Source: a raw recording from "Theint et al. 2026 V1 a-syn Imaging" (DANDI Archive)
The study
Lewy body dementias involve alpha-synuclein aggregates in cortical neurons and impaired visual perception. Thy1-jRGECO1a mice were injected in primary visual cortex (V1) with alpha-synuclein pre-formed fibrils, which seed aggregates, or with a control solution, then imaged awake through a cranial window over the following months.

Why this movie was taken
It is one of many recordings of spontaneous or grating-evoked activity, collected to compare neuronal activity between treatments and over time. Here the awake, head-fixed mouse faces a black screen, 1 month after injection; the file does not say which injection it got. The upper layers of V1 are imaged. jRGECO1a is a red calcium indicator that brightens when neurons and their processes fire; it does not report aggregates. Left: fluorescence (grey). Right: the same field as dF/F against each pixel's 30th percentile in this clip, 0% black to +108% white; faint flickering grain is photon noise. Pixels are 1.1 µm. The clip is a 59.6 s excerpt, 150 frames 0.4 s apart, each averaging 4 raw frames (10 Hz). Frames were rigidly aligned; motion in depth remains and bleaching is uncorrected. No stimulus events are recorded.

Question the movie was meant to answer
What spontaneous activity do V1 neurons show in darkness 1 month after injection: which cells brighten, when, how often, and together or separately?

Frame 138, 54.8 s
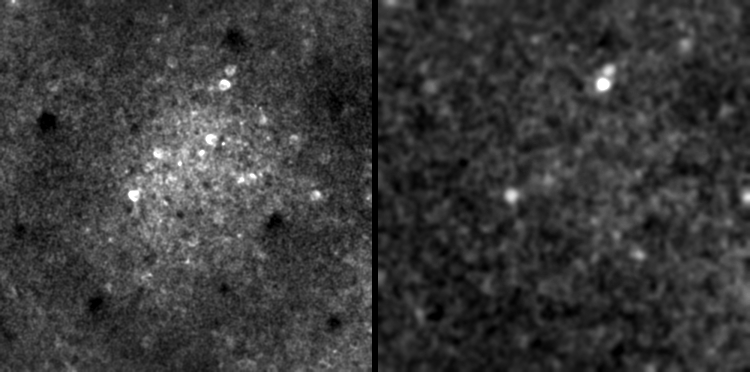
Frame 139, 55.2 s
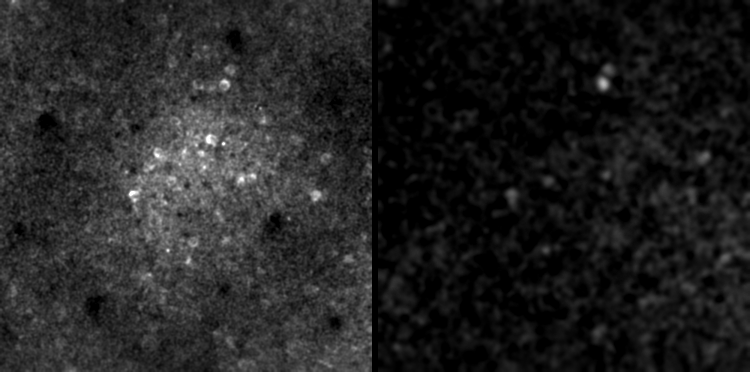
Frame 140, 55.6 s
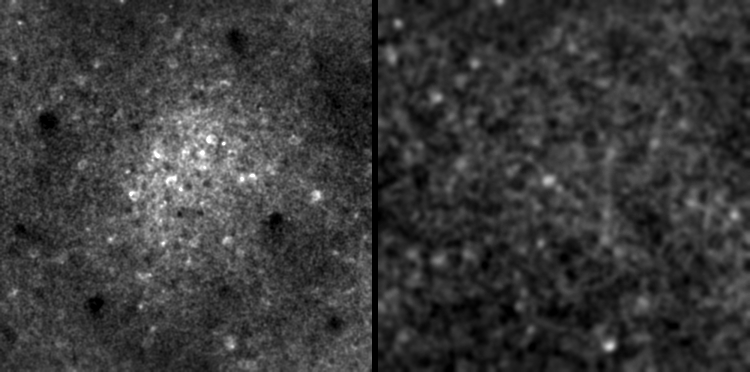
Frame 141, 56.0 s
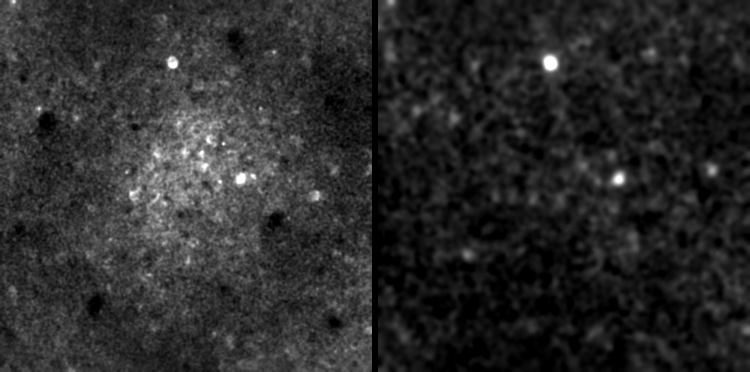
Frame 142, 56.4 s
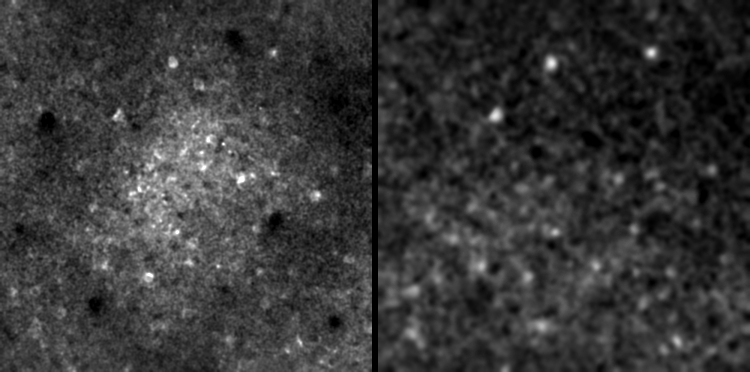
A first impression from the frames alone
Shared neuropil pulses come as a regular triplet 0.8 s apart, each recruiting different somata. Seen: neuropil is about 20% up at 54.8 s, 4% at 55.2 s, 20% at 55.6 s, 10% at 56.0 s and 18% at 56.4 s, then 7% below baseline at 56.8 s. The leading cells differ each time: the adjacent pair above the cluster at 54.8 s, a lower-edge cell and a cluster cell at 55.6 s, and about fourteen scattered somata at 56.4 s. The opening seconds have a similar train of surges at 0.8, 1.6 and 2.4 s (about 20, 15 and 11%). Established: slow rhythms of a few Hz occur in quiet mouse V1, and breathing also falls in that range. Inference: V1 may enter short rhythmic episodes in which a common drive repeats while the responding cells change. A two-frame alternation is the fastest period this sampling can show, so a quicker rhythm, or breathing-linked motion, could be aliased into it.

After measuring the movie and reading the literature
Brief shared V1 brightenings, no proven rhythm
In an awake mouse facing a black screen, the whole imaged patch of visual cortex brightens in brief bursts that each involve a mostly different handful of cells; two trains of three bursts came 0.8 s apart in one minute, but the recording is too coarse and too short to call that a rhythm.

The tests that would decide a rhythm (raw 10 Hz frames, the full 300 s, breathing and movement traces) are not available here. Within that limit: when this awake mouse faces a black screen, the neuropil of upper V1 brightens and dims as a whole. The first reader's numbers are right. At 54.8, 55.6 and 56.4 s the field rises about 20, 20 and 18%, with 4 and 10% between and -7% afterwards; the opening 2.4 s are similar with smaller pulses.

It is most likely neural. Vessels become relatively darker as the field brightens (r=-0.82), opposite to defocus and unlike uniform gain. The signal is unrelated to in-plane shift, and at 56.8 s a lower-left patch is up while the rest is below baseline. Against this, structural match to the mean falls slightly in pulses, and two of the pulses are no patchier than a gain control. The quick troughs fit this line's 110-180 ms half-decay.

Somata join in, less strongly than my first count suggested. With field gain cancelled, the three pulses have 5, 11 and 13 onsets against 4.7 on average, and the third opening pulse has only 1. Across movies, onsets follow the field in 6 of 6 (r 0.39-0.48). None of three pulse pairs shares an onset cell, but chance predicts fewer than one. So the changing cast is what sparse firing gives, not evidence of rotation.

The rhythm is unproven. Two frames is the shortest peak interval visible, and such intervals are rarer here than in phase-shuffled data (0.29 against 0.44). Averaging random bursts four frames at a time gives one big triplet in 3-11% of simulated clips, but two in only 0.1-1.6%, and the surrogate test gives p=0.009. That counts against my reading, though the statistic was chosen afterwards, has no case in five other clips, and is p=0.08 pooled. A hidden 3-5 Hz rhythm is unlikely: averaging would shrink it about five-fold (inference), and published spontaneous bouts last half a second.

In 3 of 3 large episodes the brightening begins in the upper and right field and ends lower. That cannot separate slow travel from successive local patches, and the lag statistic does not exclude zero.

Coherent V1 neuropil with more independent somata is published (PMC5519560); only the two trains remain. The source paper could not be opened. Cause and treatment are untested. Conclusion: real, ordinary shared spontaneous bursts; 'regular 0.8 s rhythm' unproven.

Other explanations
1. True short rhythmic episodes near 1.25 Hz (about 17%). For: two trains in one clip, p=0.009, 0.1-1.6% in simulations. Against: chosen afterwards, 0 of 5 other clips, 0.8 s is the sampling floor, no spectral peak.
2. Aliased 3-5 Hz rhythm (about 3%). For: such bouts are published in awake V1. Against (inference): 4-frame averaging passes only about 0.2 of a 3.75 Hz signal, so a 16% swing would need about 75% before averaging, more after indicator filtering; published spontaneous bouts last about 0.5 s, against about 2 s here.
3. Depth motion, breathing or locomotion moving the tissue (about 5%). For: structural match to the mean falls in pulses (0.78-0.80 against about 0.83; r=-0.44), as added diffuse light or newly active cells would also cause. Against: vessels get relatively darker, in-focus contrast rises (r=0.84), brightening is patchy. A depth shift that leaves vessels sharp is not excluded.
4. Laser or detector gain (about 2%). Against: vessel ratio, and a lower-left patch up while the rest is below baseline at 56.8 s. Frames 138 and 140 alone do not exceed the gain control.
5. Fibril-related hypersynchrony: cannot be tested; treatment is unknown.

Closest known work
Nearest opened: PMC5519560 (passages): mouse V1 L2/3 neuropil fluctuations are coherent to at least 200 µm and much more correlated than somata; cells filter out most of the shared signal. Same: field-wide neuropil signal with sparse, varied somata. Differs: noise correlations during gratings, other dyes, no pulse trains. Left as new: only two trains 0.8 s apart in one clip.
PMC12894671 (passages opened): spontaneous 5-Hz voltage bouts in awake V1, about 0.025-0.03 per second, about 0.5 s long. Same: short bouts without a stimulus. Differs: faster, shorter, wide-field voltage, no cells.
PMC8643497 (passages opened): alpha-synuclein fibril mice, S1; raised correlation during whisking, none when stationary. Differs: area, age, striatal injection.
PMC6181368 (passages opened) and PMC4846379 (passages opened): indicator kinetics only.
PMC8376248 (not opened; abstract): spontaneous V1 ensembles in awake mice.
PMC6476345 (not opened; abstract): 0.5-4 Hz neocortical activity in quiet waking.
PMC5955878 (not opened; abstract): V1 cells take part variably in spike-wave seizures; a disease case.

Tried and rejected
Gain artefact (vessel slope and ratio, x1.2 control); in-plane motion; defocus (vessel ratio goes the wrong way); alternating structure with injected shift and blur controls; rhythm over the clip (interval and zigzag statistics against amplitude-matched phase-shuffled surrogates); random-burst simulation through indicator decay and 4-frame averaging, which makes one big triplet unremarkable but two uncommon; active rotation of cells (overlap equals chance); my first subtractive onset counts and r of 0.53-0.70 (inflated by field brightness, replaced by); consistent travel over whole clips (varies by movie); slow indicator decay as an objection to fast troughs. Not possible here: the unaveraged 10 Hz frames, the full 300 s recording, breathing, running and pupil.

